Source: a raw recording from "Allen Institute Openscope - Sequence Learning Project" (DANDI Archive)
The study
Head-fixed mice on a running wheel passively watch three 2 s natural movie clips (A, B, C) while two-photon imaging records four visual cortical areas at two depths each. Random-order sessions come before and after training in the fixed order A-B-C. The study asks whether neurons come to predict a learned sequence, and whether this is shared across areas.

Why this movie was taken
It is one unselected excerpt of many, from a training session (repeats 128-138 of 500; two earlier training sessions on record), 13 min in. Awake male mouse 690567, Cux2-CreERT2;Camk2a-tTA;Ai93; anteromedial area (AM), 179 µm deep. GCaMP6f in upper-layer excitatory neurons brightens when a cell fires. Left: fluorescence, fixed contrast. Right: dF/F against each pixel's median in this clip, 0% black to +71% white; flickering speckle is noise. Pixels 1.21 µm; 142 frames, about 0.42 s apart, each averaging 4 raw frames, smoothed and motion-corrected, so brief events are blurred. Clips run back to back: A starts at 0.8 s, B at 2.8, C at 4.8, repeating about every 6 s. Mean running is 0-2 cm/s until 9 s, 9-47 from 9 to 39 s, then about 2 or less.

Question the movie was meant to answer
Which cells change brightness, when, and is there any relation to clip, sequence position or running?

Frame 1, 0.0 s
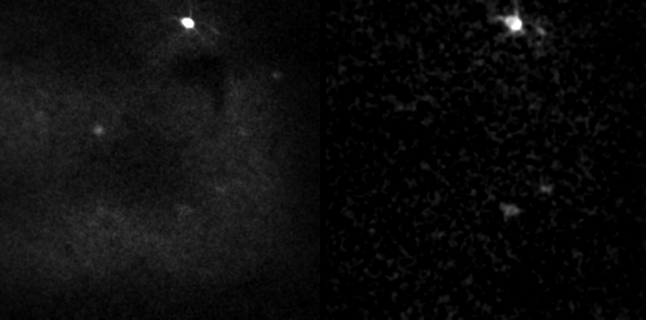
This is a patch of layer 2/3 in mouse area AM, a higher visual area that receives input from primary visual cortex and also carries signals related to movement. Its Cux2-lineage excitatory neurons express GCaMP6f: spikes open voltage-gated calcium channels, calcium binds the sensor and the cell brightens, then fades over some hundreds of milliseconds as calcium is cleared. In other upper-layer recordings firing is sparse, so most cells should be near baseline at any moment. The repeating A-B-C order lets the experiment ask whether cells follow a clip's content, its place in the learned order, or the animal's running, which in mouse visual cortex often changes response gain.

At this moment the last clip C is still playing and the mouse is almost still. One neuron dominates: its soma and the fine processes leaving it, probably dendrites, are all well above their own median, so calcium is raised through the cell, consistent with recent strong firing. Two cells farther down are weakly elevated. Another soma is visible in raw fluorescence yet shows no dF/F rise, so it is at its usual level. The rest of the population is quiet. The dark, branched gap below the brightest cell is probably a blood vessel's shadow. One frame cannot link any of this activity to clip C.

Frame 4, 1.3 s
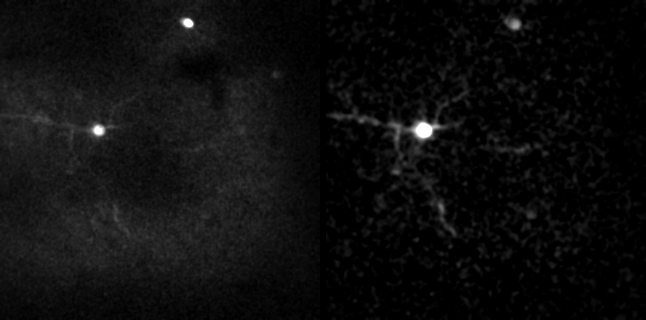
The soma that was at its usual level now fires strongly and becomes the most active cell. It is slightly raised at 0.4 s, then by 0.8 s its soma and branches light up together and stay high at 1.3 s, with the soma brighter still. Calcium across so much of the arbor suggests a burst of spikes, with action potentials probably travelling back into the dendrites and opening calcium channels there. Separate segments below and beside it rise at the same time, so they are probably its dendrites re-entering the imaging plane.

The first neuron is recovering: its processes fade by 0.8 s while its soma falls more slowly, as expected if thin dendrites clear calcium faster. Its raw soma is still at the top of the display range, so its resting level cannot be read yet. One of the two weaker cells is quiet by 0.4 s, while the other lasts to 0.8 s. Another small soma to the right rises weakly at 1.3 s, about half a second into A.

The burst straddles the change from C to A, but the faint earlier rise, if not temporal smoothing, precedes A. A late response to C, anticipation or spontaneous firing all remain possible; running is unlikely, since the mouse is almost still.

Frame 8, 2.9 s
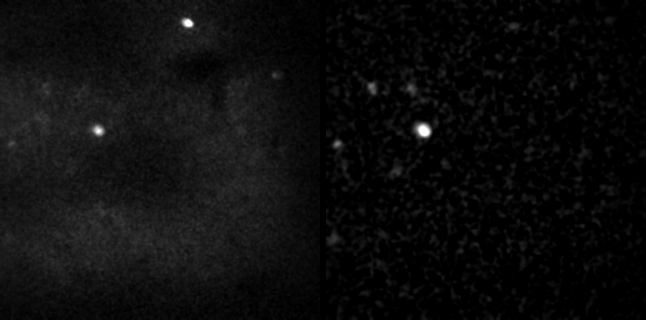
The burst in the second neuron has ended, and its calcium is being cleared compartment by compartment. Its dendrites fade by 1.7 s and are lost in the noise by 2.1 s, while the soma shrinks and dims slowly in raw fluorescence but stays well above its median at 2.9 s. This repeats the order seen in the first neuron and fits the soma's smaller surface-to-volume ratio, which slows extrusion; a few further spikes could also prolong the somatic signal. The first neuron has reached its clip median, yet its raw fluorescence is still falling, so that median is not its resting level and calcium clearance continues.

A compact spot below the bursting cell outlasts the dendrites, so it is probably a separate, weakly active soma rather than a branch; it too is fading. Meanwhile, a cell near the left edge rises at 2.5 s, before B begins, and two more above the bursting neuron are weakly raised at 2.9 s. That is too early for a clear response to B, so late A, anticipation or spontaneous firing remain possible. Running is still near zero.

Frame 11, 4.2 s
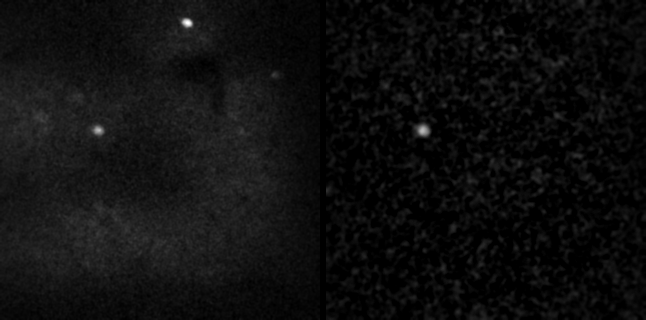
Clearance now dominates, and no cell starts a clear new response during B. The second neuron's soma falls steadily from 2.9 to 4.2 s, in raw fluorescence and dF/F alike, with no renewed rise, so its burst is probably over. It is still well above its median about three seconds after the burst began, longer than GCaMP6f usually reports a few spikes. A large calcium load that slows buffering and extrusion, or sparse continuing spikes, could explain that tail. The first neuron also keeps dimming in raw fluorescence, although its dF/F now reads zero.

The weakly raised cells near the left edge and above this neuron fade into the noise by about 3.8 s. Their activity was brief and did not build as B continued, which weakens the case for a sustained response to B. The spot below lingers to 3.8 s, then is lost, supporting a separate soma.

The slight field-wide brightening at 3.4 and 3.8 s is not a sign of neuropil activity: it adds a similar amount of light in the vessel shadow and the dark margins as in active tissue, so it is probably stray light from the screen. The mouse remains nearly still.

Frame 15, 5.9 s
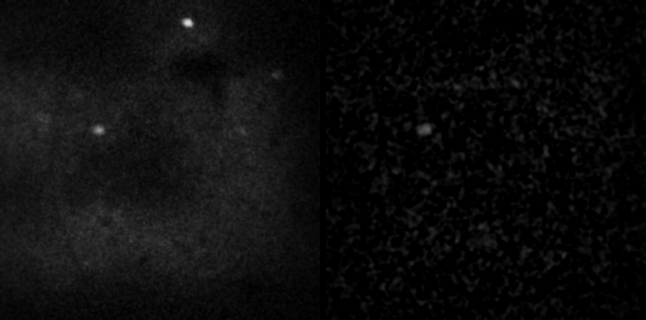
The second neuron is still clearing the calcium from its burst, and neither the end of B nor the start of C at 4.8 s interrupts this. Its somatic dF/F falls to roughly half between 4.2 and 5.9 s, with no renewed rise and no visible dendrites. The decline is close to exponential, with a time constant of about 2 s, which fits slow clearance of a large load, helped by calcium binding to the sensor and other buffers. It shows no new burst, though dwindling sparse spikes could still contribute. The first neuron is also still recovering: its raw soma loses more than a tenth of its brightness over this interval and is already below its clip median, so that median overstates its resting level and dF/F hides the tail.

No other cell starts a convincing response to C. The weak field-wide signal drops at 4.6 s and returns by 5.0 s in the vessel shadow as well as in tissue, so it is probably stray screen light and says nothing about population activity.

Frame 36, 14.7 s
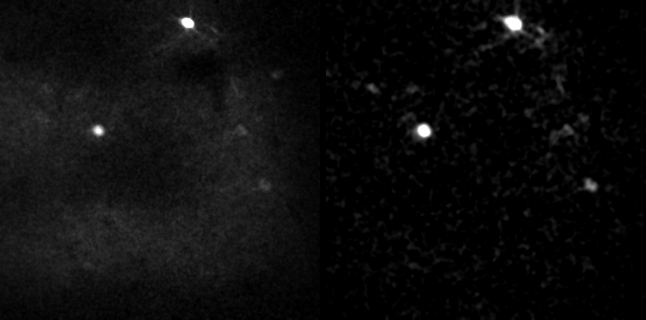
The second neuron has fired another strong burst, again around the start of A. It is at its median at 12.6 s; by 13.5 s its soma and the same pattern of dendrites are lit, and the dendrites have faded by 14.3 s while the soma stays high. At 8.8 s, however, it shows no elevation, although the first burst's tail outlasted that delay, so it gave no comparable burst near 6.8 s. Two bursts with one miss suggest a sequence-phase bias, unreliable at best.

The first neuron bursts through soma and processes at 9.3 s, early in B, and again from 13.9 s in A, peaking at 14.7 s. Its start-of-clip activity fell in C, so it follows no clip.

Near the left edge, a cell active at 8.8 s is raised again at 14.7 s, both near A-to-B. Its neighbour fires strongly at 10.5-11.4 s, starting just before C. A small lower soma fires about 0.7 s into A at 7.6 and again at 13.5 s, the first sign of an A response. From about 14 s a group of somata on the right also becomes active.

Running begins near 9 s, close to the first neuron's burst and a brief rise in a few somata, but most cells do not join, and the second neuron burst similarly at rest. The field-wide rise at 9.3-10.1 s is probably stray screen light.

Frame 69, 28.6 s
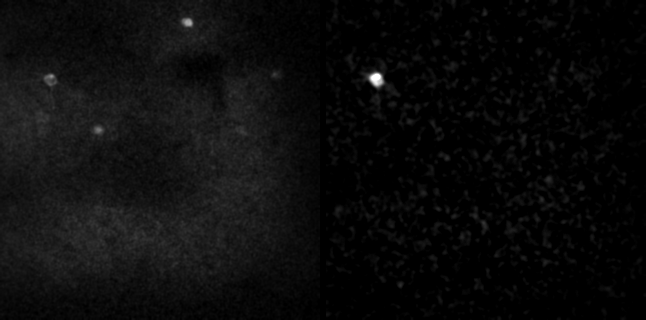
A third neuron, near the left edge, now repeats its burst at nearly the same place in the sequence. It rises weakly at 16.4 s, is strongly lit at 22.7 s and is back near its median by 24.4 s, then stays quiet through A and much of B and is high again from 28.2 s. Each rise falls just before C. It is the neighbour noted just before C at 10.9 s. Late-B content or anticipation of C therefore fits better than a response to C itself, and fixed order cannot separate these. Its raw ring shape fits cytosolic GCaMP excluded from the nucleus.

A group of somata on the right has meanwhile fired strongly in a single episode, from about 14 to 17.5 s. One of them takes until about 23 s to recover, so this was a large calcium load, and it does not recur in the next cycle.

Other cells follow A. At 19.4-19.8 s, and again at 25.2-25.7 s, the same few small somata on the right brighten 0.5 to 1 s after A begins, a stimulus-like latency. The A-to-B cell beside the third neuron is raised again at 26.9 s, and another soma at the left edge rises with it.

The second neuron shows no burst at the A starts near 18.8 and 24.8 s, and the first decays to rest, weakening sequence locking in both. The mouse runs throughout, yet firing stays sparse.

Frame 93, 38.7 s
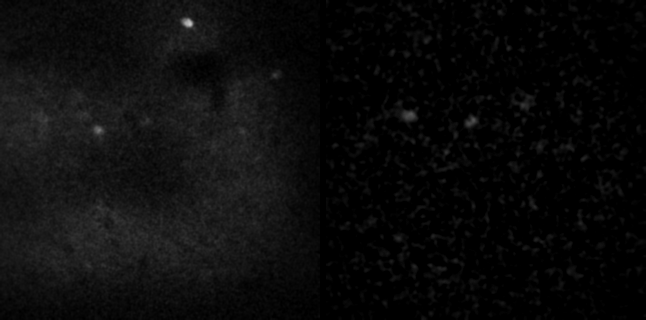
The third neuron fires in late B again, now at five B-to-C changes in a row, one of them weak. It is quiet at 33.7 s, strongly lit at 34.5 s, still high as C begins, and back at its median by 35.8 s. Each rise precedes C, so a response to C is unlikely; late-B content remains the simplest account, with anticipation possible. The quick loss suggests a short burst and efficient calcium clearance.

The A cells also keep their place. The small somata on the right and a lower one brighten together at 31.6 s and again at 37.4-37.9 s, each time 0.5 to 1 s into A, so a repeatable subset follows this clip. A lower soma rises early in C at 29.4 s, as it did at 17.2 and 23.6 s. By 38.7 s the A cells are fading and three different somata are weakly raised. The leftmost of these peaked at 38.3 s and also fired at 32.4 s, so it seems to prefer late A. Short-lived responses to different moments of the clips fit what is known for natural movies in V1, where spiking comes in brief, well-timed episodes [PMC8397750].

A line of segments on the right brightens alongside the third neuron, then changes along its length by 34.9 s, perhaps dendrites of another cell.

The first two neurons stay at rest throughout, further weakening sequence locking there. Even late in running, most cells stay near baseline.

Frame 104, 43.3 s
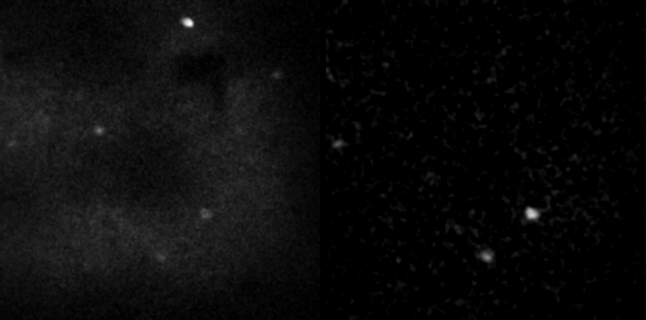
The third neuron fires in late B once more, the sixth B-to-C change in a row, now after running has dropped. Its ring-shaped soma is lit at 40.4 s, before C begins at 40.9 s, remains high at 41.2 s and has nearly faded by 41.7 s. Fast running is therefore not needed at the moment of firing. Late-B content still explains the timing most simply, with anticipation of C possible.

The first neuron bursts through its soma and processes at 39.1-39.5 s, early in B and near the end of running. The processes are lost by about 40 s. A similar burst came early in B at 9.3 s as running began, while others fell in C and A, so a link to changes in running is only a guess. Several small somata around it brighten in the same second. The field-wide brightening at that time is as large in the vessel shadow as in tissue, so it is probably stray screen light rather than arousal or neuropil activity.

Lower-right somata rise briefly in early C, including the one active early in earlier C clips, then the population is quiet at 42.5 s. By 43.3 s, early in A, two lower somata that also fired early in A near 19 s are strongly active again, and one at the left edge is weakly raised. The somata that followed A during running do not join them.

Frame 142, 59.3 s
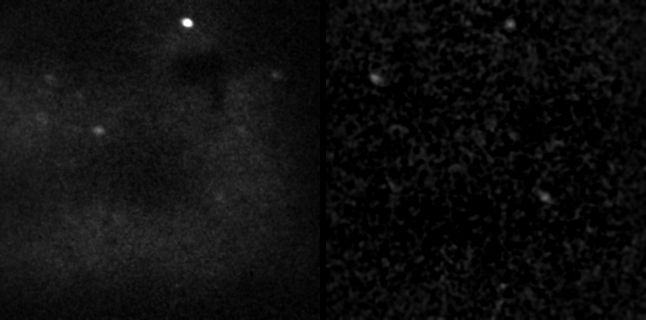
The first neuron has been in a long activity episode and is now recovering. It bursts from 43.8-44.2 s, late in A, and stays raised for about 15 s, with fresh rises that light its processes at 45.0, 48.0, 50.9 and 56.0 s before it falls from 57.6 s to a weak signal at 59.3 s. Repeated bursts in A, B and C, each added before the last has cleared, explain the plateau better than slow clearance alone, and they follow no single sequence position. Running is not needed, since the mouse is nearly still.

The third neuron fires before C at 46.7, 52.2 and 58.5 s, so it has now risen at nine B-to-C changes in a row, at rest as in running. Its neighbour is raised near B onset at 50.9 and 57.2 s. The two lower somata active early in A at 43.3 s fire again at about 49.2-49.6 s and, more weakly, near 55 s, so they too follow A; another lower soma joins at 55.5 s. The early-C soma fires again at 53.4 s.

The small right-hand soma that responded strongly to A during running is silent in two of these three A clips and weak in the third. A change in gain with running could explain that, but so could drift in the response over time.

No dendrite-wide burst appears at the A starts near 42.9, 48.9 or 54.9 s in the second neuron.

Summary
Layer 2/3 neurons in AM fire sparsely, and GCaMP6f reports each burst as a fast calcium rise followed by slower clearance, with dendrites fading before the soma. Two kinds of activity coexist. Many small somata give brief rises at a fixed moment of the clips: of 28 active somata examined, about half repeat their timing from cycle to cycle more than chance allows. A few bright neurons instead give large bursts unrelated to the clips. The second neuron burst at about 0.8 and 13 s, decaying with a time constant near 2 s each time, and never again. The first burst at the start, near 9, 14 and 39 s, and then repeatedly from 44 s, staying raised for about 15 s. Its long activity lifts its own median, so dF/F understates it. Most cells stay near baseline at any moment.

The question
Largely answered for sequence position. The third neuron rises in the last half second of B and fades during C in nine consecutive cycles (10.5 to 58.5 s), missing only the first. Several somata fire 0.3 to 1 s into A, others near A-to-B or early in C. Fixed order alone cannot separate content from anticipation. However, in a recording of the same field five days earlier, before training and in random order, the third neuron rose at the end of all six B clips, whether grey, A or C followed, and A cells again followed A. Clip content is therefore sufficient; training may still have changed response size. The first and second neurons have no reliable phase. Running (9-39 s) did not recruit the population: the rate of new rises was similar before, during and after. In other work, running lowers average activity in AM while making responses more reliable [PMC8967903].

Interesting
1. Membership of the A group shifts. Two right-hand somata responded in four consecutive A clips during running (19-38 s) but little or not at all once the mouse stopped, while two lower somata fired in all three later A clips. Running could select which cells respond, but one bout cannot separate this from slow drift. Confidence is low to moderate. Compare many bouts across the 500 repeats.

2. The second neuron produced two similar large bursts about 12 s apart, then none for over 45 s. In the earlier recording it burst several times a minute, also without a fixed clip. It could depend on internal state or simply burst irregularly. The pattern is clear, its cause unknown. Test against pupil and facial movement, with electrophysiology to separate spiking from slow clearance.

3. The first two neurons have filled somata even at rest and recover over seconds, whereas the third shows a ring and recovers within about a second. Indicator entering the nucleus can accompany altered calcium dynamics [PMC9699699], but the filled cells also had the largest bursts. Confidence is low. Test with nuclear labelling and decay times matched for burst size.

The faint field-wide brightening during B is not neuropil activity: it is equally large in the vessel shadow and dark margins and follows clip identity, as light from the screen would.

